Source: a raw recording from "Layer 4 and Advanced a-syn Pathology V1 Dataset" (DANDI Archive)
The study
Alpha-synuclein preformed fibrils, which seed Lewy-like aggregates, were injected into mouse primary visual cortex (V1), and neuronal calcium was imaged there in vivo, in layer 4 at 3-6 months after injection and, in another mouse line, at a later stage of pathology.

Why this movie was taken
It is one of many recordings collected to follow V1 activity after injection; nobody chose it for what it shows. It is a two-photon recording of a live Scnn1a-Cre:GCaMP8s mouse at 3 months. The file does not say whether this mouse got fibrils or was a control. GCaMP8s, targeted mainly to layer 4 excitatory neurons, brightens when they fire; it does not label aggregates. The run is labelled DG, read as drifting gratings; stimulus times are not stored. Left: fluorescence, fixed contrast. Right: same field, dF/F above each pixel's 30th percentile in this clip, 0% (black) to +45% (white); fine speckle is noise, embossed edges are tissue motion. The clip is 59.6 s of a longer run: 150 frames, 0.4 s apart, each averaging 4 raw frames (10 Hz), so faster changes are blurred. Frames were rigidly aligned and smoothed; bleaching was not corrected. Scale is not recorded; the view may be rotated or mirrored.

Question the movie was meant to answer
Which labelled cells or areas, if any, change in calcium signal during a visual stimulation run, when, and how strongly?

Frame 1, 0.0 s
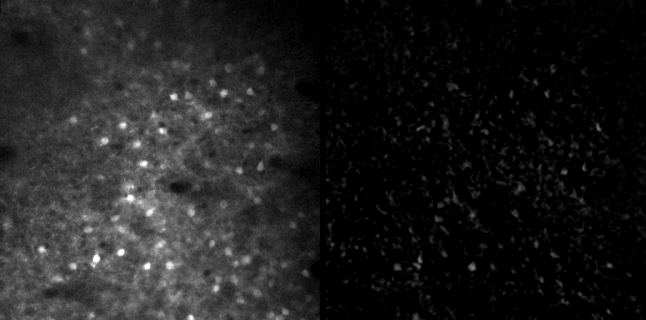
Excitatory neurons of layer 4 in primary visual cortex, the main target of visual thalamic input, are being watched through their own calcium. In other work, thalamic axons and local recurrent synapses depolarise these cells, each spike admits calcium through voltage-gated channels, and GCaMP8s brightens within tens of milliseconds and fades more slowly. Drifting gratings should engage cells tuned to particular orientations or directions, so responses should be sparse and change with the stimulus. Fibril-seeded alpha-synuclein aggregates could disturb that balance, but this animal's treatment is unknown and aggregates are unlabelled.

At this moment the network appears near rest. Dozens of compact somata stand out from a diffuse glow of neuropil, the mesh of dendrites and axons, interrupted by dark gaps that are probably blood vessels; the dimmer edge may reflect sparser expression or vessel shadowing. Bright somata are not necessarily firing, since indicator level and resting calcium also set brightness. The dF/F map is the better guide: it holds mostly noise-level speckle, with only a few soma-sized spots modestly above baseline, two of them low in the close-up. These may be weakly active cells or decaying earlier transients; no coordinated population response is evident.

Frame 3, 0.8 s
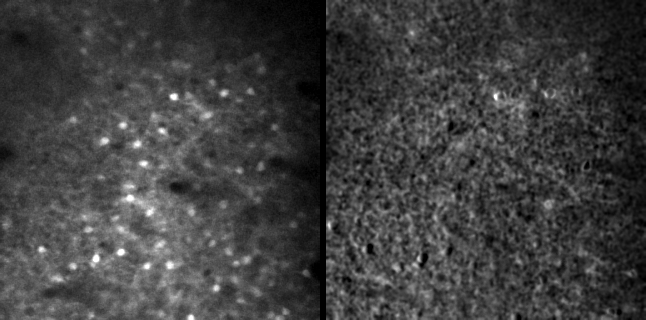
The layer 4 network's background calcium signal rises within 0.8 s, mainly in the neuropil rather than in distinct cells. Across most of the field dF/F climbs from near zero through an intermediate level to a diffuse grey, about 11-17% above baseline in every region, while most somata do not stand out above it. A shared rise like this would fit many dendrites and axons receiving synchronous drive, from a grating or from a change in arousal or running; without stimulus times these cannot be separated. In other work on V1, neuropil responds to moving gratings and fluctuates coherently over at least 200 µm (PMC5519560, layer 2/3).

Several somata show paired bright and dark edges by 0.8 s, but the tissue was displaced about as far at 0.0 s, before the rise, so sideways movement does not explain it; a focus or brightness change is still possible. The bright crescent on the soma above the central vessel is not good evidence of firing. One dim cell right of that vessel is a better candidate, brightening as a compact spot at both 0.4 and 0.8 s. The two lower spots noted earlier no longer stand out, consistent with decay or movement.

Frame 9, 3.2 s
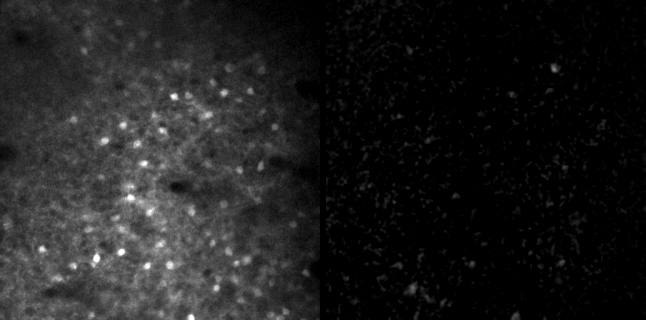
A few layer 4 neurons produce brief calcium transients while the shared neuropil signal falls away, so activity here looks sparse rather than population-wide. Near the upper edge, one soma toward each side brightens compactly at 2.4 s and peaks together at 2.8 s. The right one, the stronger, is still faintly lit at 3.2 s, as expected if a short spike burst had ended and calcium was being cleared. The dim cell right of the central vessel brightens again by 2.0-2.8 s, then fades. Their overlapping timing could reflect shared tuning or spontaneous firing. The soma above the central vessel glows compactly at 1.2 s, when its edges are less embossed, so it may have fired briefly.

The diffuse signal drops by 1.6 s, rebounds by nearly 10% at 2.8 s, then falls just below baseline by 3.2 s. The tissue is most displaced at 2.0-2.4 s, when the diffuse signal is low, so sideways movement is not what lifts it. Shared neuropil calcium remains the likelier source, though a focus or brightness shift cannot be excluded.

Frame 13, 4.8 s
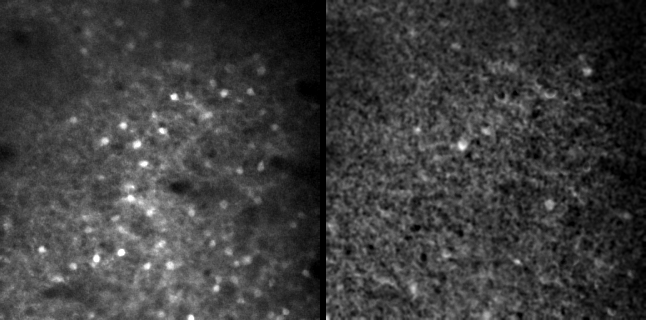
Layer 4 activity stays sparse: one soma up and left of the central vessel gives the strongest response, probably a burst of spikes admitting calcium. It brightens weakly at 3.6 s, fades to baseline by 4.4 s, then jumps toward the top of the dF/F scale at 4.8 s and visibly brightens in raw fluorescence. The dim cell right of the vessel and one near the upper right margin also light up compactly at 4.8 s. A different cell near the upper left edge glows at 3.6-4.0 s, fades by 4.4 s and is modestly lit again at 4.8 s, so active cells change over about a second, as expected from differing tuning or spontaneous firing.

The diffuse signal swings again, up at 3.6 s, near zero at 4.4 s and 11-15% above baseline at 4.8 s. Nearly all somata rise with it at 4.8 s, so this is a shared increase rather than a sideways slip that would darken some cells. Synchronous neuropil input fits, and light from the neuropil would add to each soma's signal; a focus or brightness shift is not excluded. The single-frame soma responses at 4.8 s are therefore provisional.

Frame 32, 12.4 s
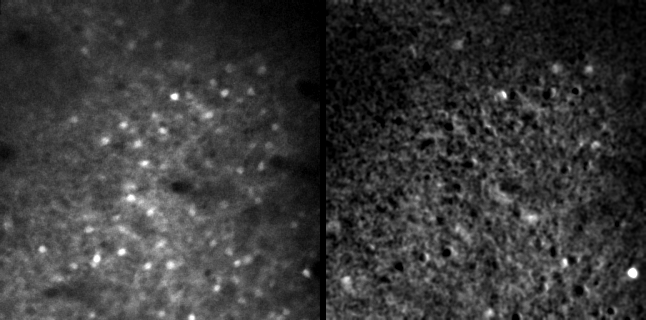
Layer 4 now gives its strongest run of responses so far, passing through several cells within about two seconds. At 10.4-11.2 s two somata up and left of the central vessel, a dim neuron just above the right-hand dark gap and the left member of an upper right pair reach or approach the top of the dF/F scale. At 11.6-12.0 s the soma above the central vessel saturates, with a thin process lit beside it, while the right member of that pair peaks. Shared input or similar tuning could explain each group.

A neuron beside the dark gap at the lower right margin carries the clearest sustained signal. It is elevated from 7.6 s and saturates the display from 11.2 s; its raw fluorescence reaches roughly two and a half times baseline at 11.6-12.0 s. GCaMP8s clears within about a second after brief activity, so it probably fired repeatedly, whether grating-driven or spontaneous. The strong responder up and left of the vessel is still bright at 6.0 s and much weaker by 6.8 s, which supports that response.

The diffuse signal builds to about 20% above baseline at 10.4 s, then returns to near baseline by 11.2 s. Synchronous neuropil input fits the rise; dark-edged somata at 12.4 s do show tissue displacement.

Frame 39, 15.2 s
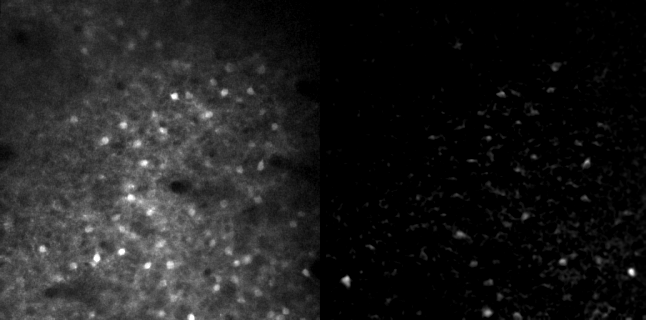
Layer 4 shifts its activity to a partly new set of neurons while the lower right margin cell stays elevated. That cell is lit in every frame, dips at 13.2 s and still stands out at 15.2 s, so it has probably kept firing or is repeatedly re-excited, since one brief burst should have cleared. A lower left neuron, faint at 13.2 s, switches on strongly by 14.0-14.4 s and persists at 15.2 s. The soma above the central vessel brightens again at 13.2-13.6 s, a lower-edge neuron stays lit from 12.8 s, and a soma beside the right-hand dark gap brightens modestly at 14.8 s.

In the upper right pair, the right member glows at 13.6 s, both are lit at 14.0 s, and the left dominates at 14.4-14.8 s, so they share drive only in part. Changing gratings could produce this turnover, but so could spontaneous firing.

The diffuse signal climbs over about a second to roughly 20% above baseline at 14.4 s, then falls below baseline by 15.2 s. The tissue is unsteady here, yet the most blurred moment, 13.2 s, has a low diffuse signal, so movement alone does not lift it; a shared neuropil input that ends is more likely. Neurons still lit at 15.2 s are stronger candidates for real responses.

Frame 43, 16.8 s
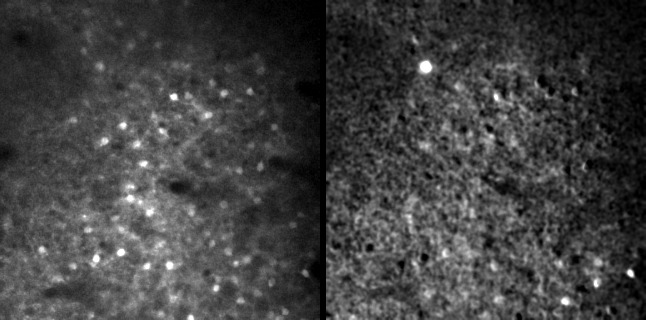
A layer 4 neuron near the upper left edge, only weakly active until now, gives the clearest new response, probably to a train of spikes whose calcium entry outpaces clearance. It is faint at 16.0 s, already at the top of the dF/F scale at 16.4 s, and by 16.8 s its dim soma has more than doubled in raw fluorescence. Because its rise begins against a dark background, a focus shift is unlikely to explain it.

The lower left neuron fades at 15.6 s and is gone by 16.0 s, as expected if firing stopped and calcium was cleared. The lower right margin cell remains lit, while one neuron near it brightens strongly at 16.4 s and another, faint at 16.4 s, by 16.8 s. This turnover fits changing stimulus preference or spontaneous activity.

The diffuse signal stays low to 16.0 s, then climbs to about 14% above baseline by 16.8 s, evenly across the field. The tissue is displaced at 16.8 s, giving some somata dark edges, but the somata as a group rise with the neuropil, so shared input is the likelier cause of the rise. The second neighbour has only begun to brighten and is less certain.

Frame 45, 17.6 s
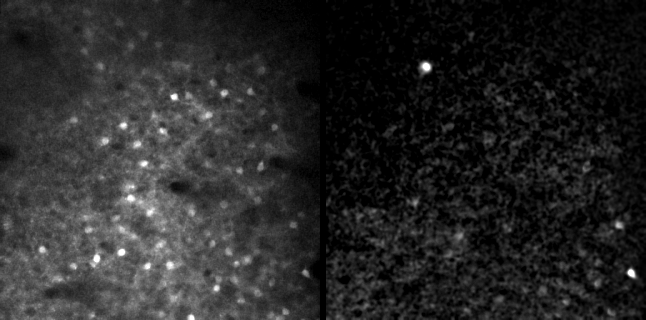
The upper left neuron's firing is winding down: the dF/F map stays at its ceiling through 17.6 s, but raw fluorescence falls smoothly from about 130% to 80% above baseline in 0.8 s, as expected if spiking has slowed and calcium is being cleared. That persistence while most of the surrounding signal disappears supports the response as real. The lower right margin cell likewise remains strongly lit.

Other layer 4 cells respond more briefly. Of the two neighbours that lit up near the margin cell, one is dimmer at 17.2 s and the other holds until then; both are faint by 17.6 s. Each rose and fell over successive frames, so both probably fired short bursts. A cell just above the margin cell brightens modestly at 17.2 s and holds. Below and left of the central vessel, one soma glows at 17.2 s and fades by 17.6 s.

The diffuse signal falls in steps over 0.8 s, from about 14% to 10% and then 2% above baseline, leaving a weak residue mainly in the lower field. This graded, regional decline resembles waning neuropil calcium more than tissue snapping back into place, although dark-edged somata do vanish over the same time.

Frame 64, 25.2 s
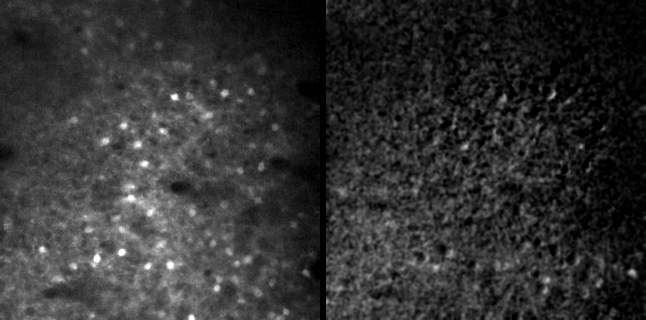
Layer 4 loses its two most sustained responses, and a rhythm in its activity becomes clear. The left member of the upper right pair has now brightened near 2.8, 6.8, 10.8, 14.4, 18.8 and 22.8 s, about every 4 s. Five other runs from this dataset, in four mice including this one, carry the same 4 s rhythm at nearly the same phase from the start of the run, so it probably follows the stimulus cycle. This cell would then respond on almost every presentation, which suggests weak selectivity for direction.

The upper left neuron is much dimmer by 18.8 s, flickers weakly to 22.0 s and is gone by 22.8 s, as expected if firing stopped and calcium was pumped out or taken into stores. The lower right margin cell dims from 18.8 s and is lost by 22.8 s, then returns modestly from 24.4 s. Around the central vessel, the cell to the right responds strongly at 22.0 s and fades by 22.8 s; one up and left glows at 21.6-22.0 s and more strongly at 24.4 s. A different upper left neuron is lit at 22.0-22.8 s, and a lower left one at 23.2-23.6 s.

The diffuse signal jumps at 21.6 and 24.4 s and falls below baseline between. Embossed edges at 25.2 s make the margin cell's signal in that frame less certain.

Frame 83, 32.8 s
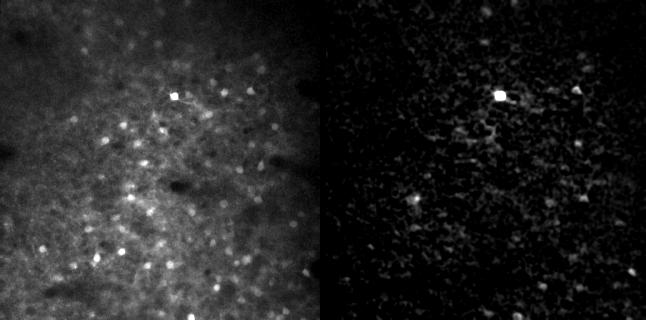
A layer 4 neuron above the central vessel probably fires a strong burst: unlit at 31.6 s, it rises at 32.0 s, saturates the dF/F scale at 32.4-32.8 s and its already bright soma brightens in raw fluorescence. A thin process beside it, in the same place as at 11.6-12.0 s, also brightens, possibly a dendrite filled with calcium by back-propagating spikes; a second streak appears below it. The low background at 32.8 s makes displacement an unlikely sole cause.

At 26.4 s a lower left neuron lights up with short branches radiating from its soma, consistent with calcium entering soma and proximal dendrites together, and a cell just below and right of the vessel lights with it; both are nearly gone by 26.8-27.2 s. Others respond briefly, including the cell right of the vessel at 28.8 s and a lower right one at 29.2-29.6 s. The rhythmic upper right cell peaks at 26.8 and 30.4-30.8 s, on its 4 s beat.

The lower right margin cell is faint at 27.6 s and peaks at 29.2 and again at 32.0-32.4 s, so repeated bursts look real. The diffuse signal jumps from below baseline at 28.4 s to a plateau of about 9-14% lasting to 30.4 s, then returns to baseline by 31.6 s; the sustained plateau fits shared neuropil input better than brief displacement.

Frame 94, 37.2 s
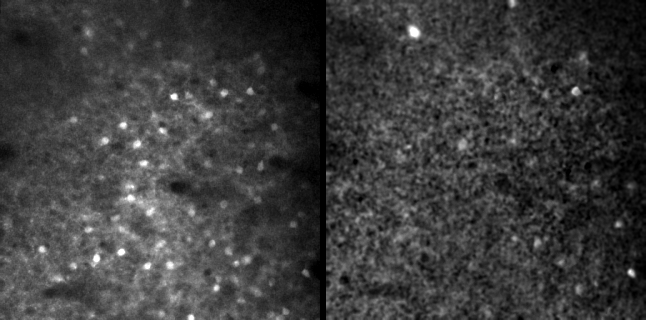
The layer 4 neuron above the central vessel stops its strong burst and clears its calcium. It stays at the top of the dF/F scale through 34.0 s and close to it at 34.4 s, weakens by 34.8 s, is faint by 35.2-36.0 s and gone by 36.4 s. This smooth decline, continuing through swings in the background, supports real firing followed by calcium removal; about two seconds at the ceiling suggests prolonged spiking rather than one brief burst.

The lower right margin cell dims by 35.2 s, brightens at 36.0 s, dips and is strong again at 37.2 s, so repeated bursts fit better than unbroken firing. A lower right neuron inward of it lights at 33.6 s and fades. A lower left cell and the rhythmic upper right cell both peak near 34.8 s, the latter on its 4 s beat, as does an upper left cell.

At 37.2 s an upper left neuron, unlit at 36.4 s and rising at 36.8 s, saturates the scale and brightens in raw fluorescence, while an upper right cell relights. Diffuse signal rises with them by about 12% while the tissue is well aligned, which favours shared input over sideways movement. A smaller rise at 35.6 s is confined to the lower field, unlike a change in overall brightness; streaked somata at 36.0 s do show movement.

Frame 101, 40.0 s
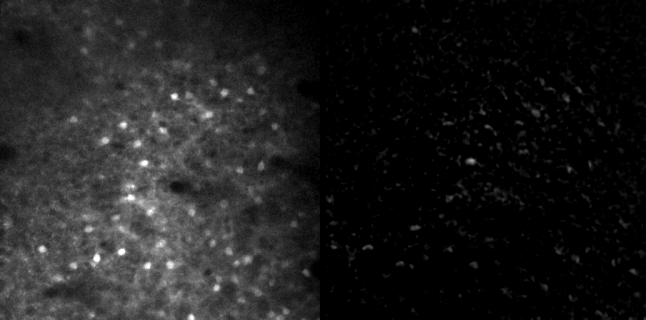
A lower left layer 4 neuron probably fires a brief, strong burst as the upper left cell's response ends. It brightens from 37.2 s, saturates the dF/F scale at 38.0-38.4 s with short branches leaving its soma, and brightens about 45% in raw fluorescence, so calcium probably rose in soma and proximal dendrites together. It is the same cell as at 26.4 s. By 39.2 s about half of that signal has cleared. The cell just below and right of the central vessel flashes with it at 38.4-38.8 s, as it did at 26.4 s; this repeated pairing suggests shared drive, though twice is weak evidence.

The upper left neuron stays bright to 38.0 s, drops at 38.4 s and is nearly gone by 39.2 s, a shorter response than the one at 16.4-18.4 s nearby. The rhythmic upper right cell is silent near 38.8 s, missing its beat for the first time. The lower right margin cell holds to 38.4 s, then nearly disappears. Two upper right neurons light at 39.2 s and fade, while one up and left of the vessel brightens at 39.6 s.

The diffuse signal holds 12-15% above baseline through 38.0 s and falls to just below it by 40.0 s. A plateau lasting over a second fits shared neuropil input that wanes, although embossed tissue at 38.4 s shows some displacement too.

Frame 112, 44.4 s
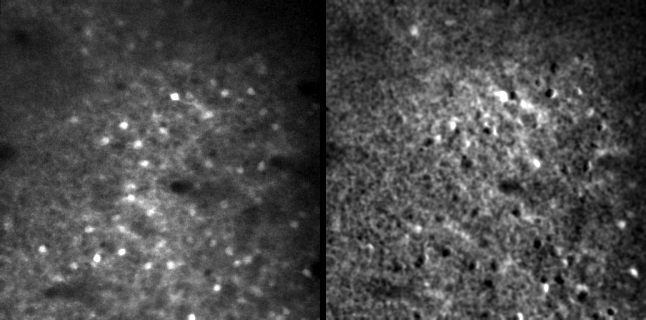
Layer 4 keeps activating a few cells at a time, most clearly the dim neuron just above the right-hand dark gap, which also fired near 10.8 s. It brightens from 42.0 s, saturates the dF/F scale at 42.8 s and leaves only a small residue by 43.6 s, consistent with a short spike burst followed by rapid calcium clearance. An upper right neuron is strongest at 41.2 s and fades through 41.6-42.0 s. Two neurons near the upper left edge take turns, one lit at 41.6 s and the other at 42.0-42.8 s, before the first relights at 44.4 s; differing tuning or spontaneous firing could explain this. The rhythmic upper right cell is lit again at 42.8 s.

The diffuse signal sits 10-12% above baseline in the upper field at 42.4 s but only 3-4% in the lower field, a regional pattern a simple brightness change would not give. It then falls about 11% below baseline at 43.6 s and jumps to nearly 20% above by 44.4 s, the largest single rise here. Synchronous neuropil input fits a step this fast, but the tissue is also displaced at 44.4 s, with paired edges on some somata. The lower right margin cell's return and the bright soma above the central vessel, the latter with a dark edge beside it, are therefore provisional.

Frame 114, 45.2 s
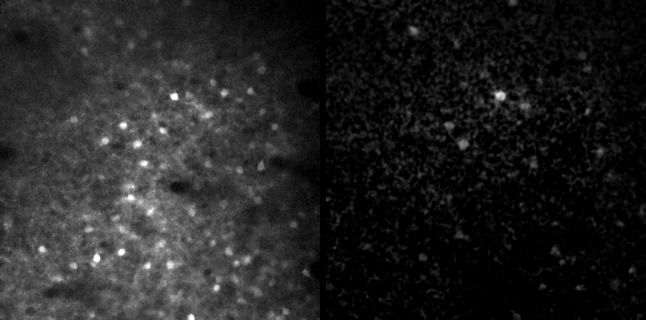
The layer 4 neuron above the central vessel probably did fire: its response, provisional at 44.4 s, stays compact and bright in dF/F through 45.2 s, after the paired edges and most of the diffuse signal have gone. It dims only modestly, as expected if calcium clearance is just beginning or spiking continues at a lower rate. A neighbour beside it fades faster, and the upper left neuron keeps a moderate signal.

Two somata up and left of the vessel are also moderately lit at 45.2 s. The lower one emerges as a compact spot only as the background falls, so a small calcium rise is plausible. A cell up and right of the vessel fades to a trace, and the lower right margin cell, still lit at 44.8 s, nearly disappears, leaving its return brief or partly displacement.

The diffuse signal falls in steps, from about 18% to 9% and then to baseline in 0.8 s. The tissue is back in place by 44.8 s, when half the rise remains, so sideways displacement was not its main cause. A fast rise with a graded fall over about a second is how a volley of shared neuropil input would look through GCaMP8s.

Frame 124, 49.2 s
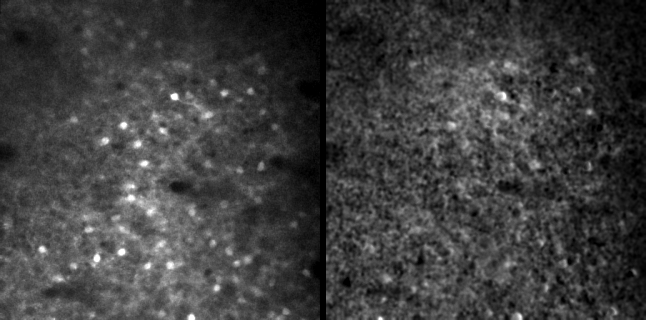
Layer 4 ends one response and briefly recruits other neurons. The neuron above the central vessel is no longer distinguishable by 46.0 s, so the clearance that seemed to begin at 45.2 s finished within 0.8 s, favouring a burst that had stopped over continued spiking. A lower right neuron, inward from the margin cell, is strongly lit at 46.0 and 46.4 s and lost by 47.2 s, probably a short burst. One upper right cell is lit at 46.0-46.4 s; the rhythmic one appears at 46.4 s and persists to 47.2 s, and an upper left cell peaks at 46.8 s. Both fall on the 4 s beat despite a falling background.

By 48.0-48.4 s almost every soma and the neuropil sit at or below baseline, 8-11% below at 48.4 s. The tissue is then at its usual position and sharp, so this trough looks like a pause in shared input rather than loss of focus, though a brightness change is not excluded and weak calcium rises could be hidden. The diffuse signal then climbs in two steps to about 12-17% by 49.2 s, strongest in the upper field, as a new shared drive would. The bright crescent on the soma above the vessel has a dark edge, so its apparent reactivation is provisional.

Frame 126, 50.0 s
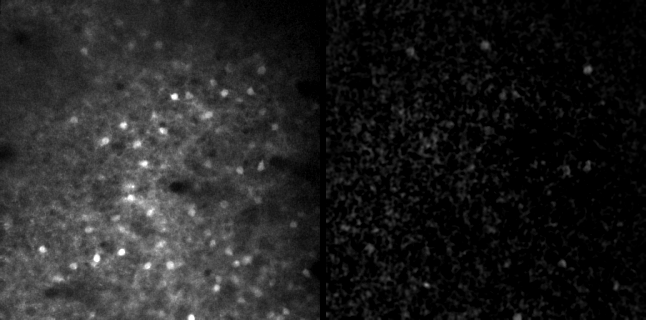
Layer 4 returns to weak, scattered activity, with no strong burst visible. The apparent reactivation above the central vessel at 49.2 s loses much of its signal by 49.6 s along with its dark edge and is nearly gone by 50.0 s, so displacement probably contributed, although a very short burst could also clear that fast. One neuron up and left of the central vessel glows compactly at 49.6 s only, too briefly to be sure of.

The better candidates keep a modest signal as the background falls. One upper right cell, one lower left and one lower right are lit at both 49.6 and 50.0 s, consistent with a few spikes or slow calcium clearance. Two upper-edge somata and two beside the right-hand dark gap stand out at 50.0 s, but in a single frame they remain provisional.

The diffuse signal falls from about 14% to 8% and then to baseline in 0.8 s, slightly further on the right. The tissue is already steady at 49.6 s while half the rise remains, so waning neuropil input explains the graded fall better than tissue returning to position.

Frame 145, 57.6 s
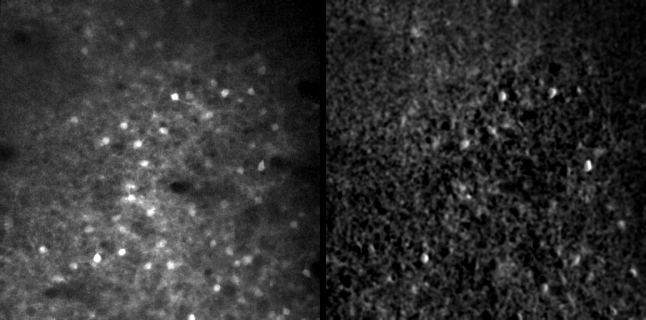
The layer 4 neuron above the central vessel, already active at 11.6, 32.4 and 44.4 s, fires again. It brightens from 52.8 s and is near the top of the dF/F scale at 53.6 s as a compact spot without a dark edge, brightening in raw fluorescence, then fades over about a second and a half as calcium is cleared. One soma above it lights from 52.8 s and one upper right neuron peaks at 53.6 s, and the neuropil around it glows faintly while most of the field stays dark. This could be local shared input, although uneven focus could also do it.

At 54.4-54.8 s an upper left neuron and the rhythmic upper right cell peak together, as they did at 2.8, 34.8, 42.8 and 46.8 s, each time on the 4 s beat; the upper right cell was only faint near 50.8 s. At 56.4 s the upper soma relights more weakly, with two upper right cells. A lower left neuron brightens at 56.0-56.4 s, dims at 56.8-57.2 s and brightens again at 57.6 s.

The diffuse signal dips below baseline at 52.4 and 55.2 s and rises about 7% by 57.6 s, mostly in the upper field. The tissue is also displaced at 57.6 s, so the bright, stretched soma beside the right-hand dark gap and the lower left signal are provisional.

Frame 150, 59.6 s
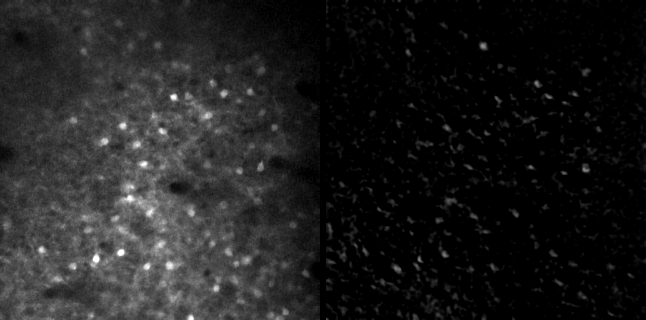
Layer 4 ends the clip as it has mostly behaved, with a few neurons giving brief responses. The soma beside the right-hand dark gap, provisional at 57.6 s, stays compact at 58.0 s after most embossed edges have gone, dims at 58.4 s and is lost by 58.8 s. That decay resembles calcium clearance after a burst, so it probably fired. The lower left neuron is already indistinct at 58.0 s, so its signal at 57.6 s may have been partly displacement.

A dim upper left neuron peaks at 58.4 s and the rhythmic upper right cell at 58.8-59.2 s, close to the 4 s beat; the latter has now brightened on 14 of 15 beats. One upper-edge and another upper right neuron light together at 59.2 s; both are weaker at 59.6 s, the upper-edge cell clearest. Shared input is possible, but one coincidence is weak evidence.

The diffuse signal dips below baseline at 58.8 s, rebounds and falls again, while fine streaks at 59.6 s, with the tissue clearly displaced, come with a low rather than a raised diffuse signal. The 4 s rhythm probably marks the stimulus cycle, but without stimulus identities direction tuning cannot be read, and without treatment identity no alpha-synuclein effect can be inferred.

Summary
Layer 4 excitatory neurons receive thalamic and recurrent input. Spikes admit calcium, which GCaMP8s reports until the cell clears it. Here activity stayed sparse, with small, changing sets of neurons giving transients of roughly one to a few seconds. A 4 s rhythm ran through it: one upper right neuron brightened on 14 of 15 cycles, from 2.8 s, and the neuropil followed the same period, as in five other runs from this dataset at nearly the same phase. This is probably the stimulus cycle. A lower right margin neuron was the most persistent, elevated from 7.6 s, peaking at 11.6-12.0 s, lit through 17.6 s, lost by 22.8 s and active again from 28.8 s to about 38 s. An upper left neuron peaked at 16.8 s and faded over several seconds. The neuron above the central vessel fired at 11.6-12.0 s, longest at 32.4-34.4 s, near 44.4-45.2 s and at 52.8-53.6 s. Three other cells fired strongly at 10.4-11.2 s. One lower left cell responded at 26.4 and 38.4 s, another at 14.4 s, and another upper left cell at 37.2 s. Diffuse signal often rose within 0.4-0.8 s, and several rises fell back over about a second; sideways displacement explains only about a tenth of its variation. Responses became fewer toward the end while mean brightness fell about 5%, so bleaching or adaptation may contribute.

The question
The movie answers this in good part. It shows which cells changed and when: the margin cell rose roughly 150% in raw fluorescence (11.6-12.0 s) and the upper left neuron about 130% (16.8 s), both far above the +45% display ceiling; the neuron above the vessel also clipped the raw panel, so its peak is unknown. Many other cells changed by 20-40%. Diffuse changes reached about 20% (10.4, 14.4, 44.4 s). They came with little displacement at 37.2 s, persisted at 44.8 s after the tissue had realigned, differed between upper and lower field at 35.6 and 42.4 s, and were smaller in the brightest structures, so neuropil calcium is the likeliest main source, with focus or brightness changes not excluded. The shared 4 s rhythm suggests responses to repeated stimuli. Stimulus identities are missing, so direction tuning cannot be read, and unknown treatment prevents any conclusion about alpha-synuclein.

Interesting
First, the upper right neuron responded on nearly every 4 s cycle, while most cells responded only occasionally, and the neuropil peaked about a second earlier in the cycle. It may be broadly tuned, or driven by stimulus offset or the blank; I am fairly sure of the rhythm and unsure of the cause. Aligning the run to its stimulus log, with blank trials, would test it.

Second, the margin neuron was active repeatedly and far longer than most neighbours. It could be broadly tuned, strongly driven or abnormally excitable; its activity is fairly certain, its cause is not. Compare its responses across directions and grey screen, and fibril-injected with control mice, with post hoc aggregate staining.

Third, short branches brightened with the lower left soma at 26.4 and 38.4 s, and a thin process beside the upper neuron at both 11.6-12.0 and 32.4-32.8 s. Strong bursts may carry calcium into proximal dendrites; recurrence in the same place makes me moderately sure, though overlapping processes could mimic it. Faster, higher-magnification imaging with a sparse structural label and a calcium-insensitive red marker would test this and separate neuropil calcium from movement.

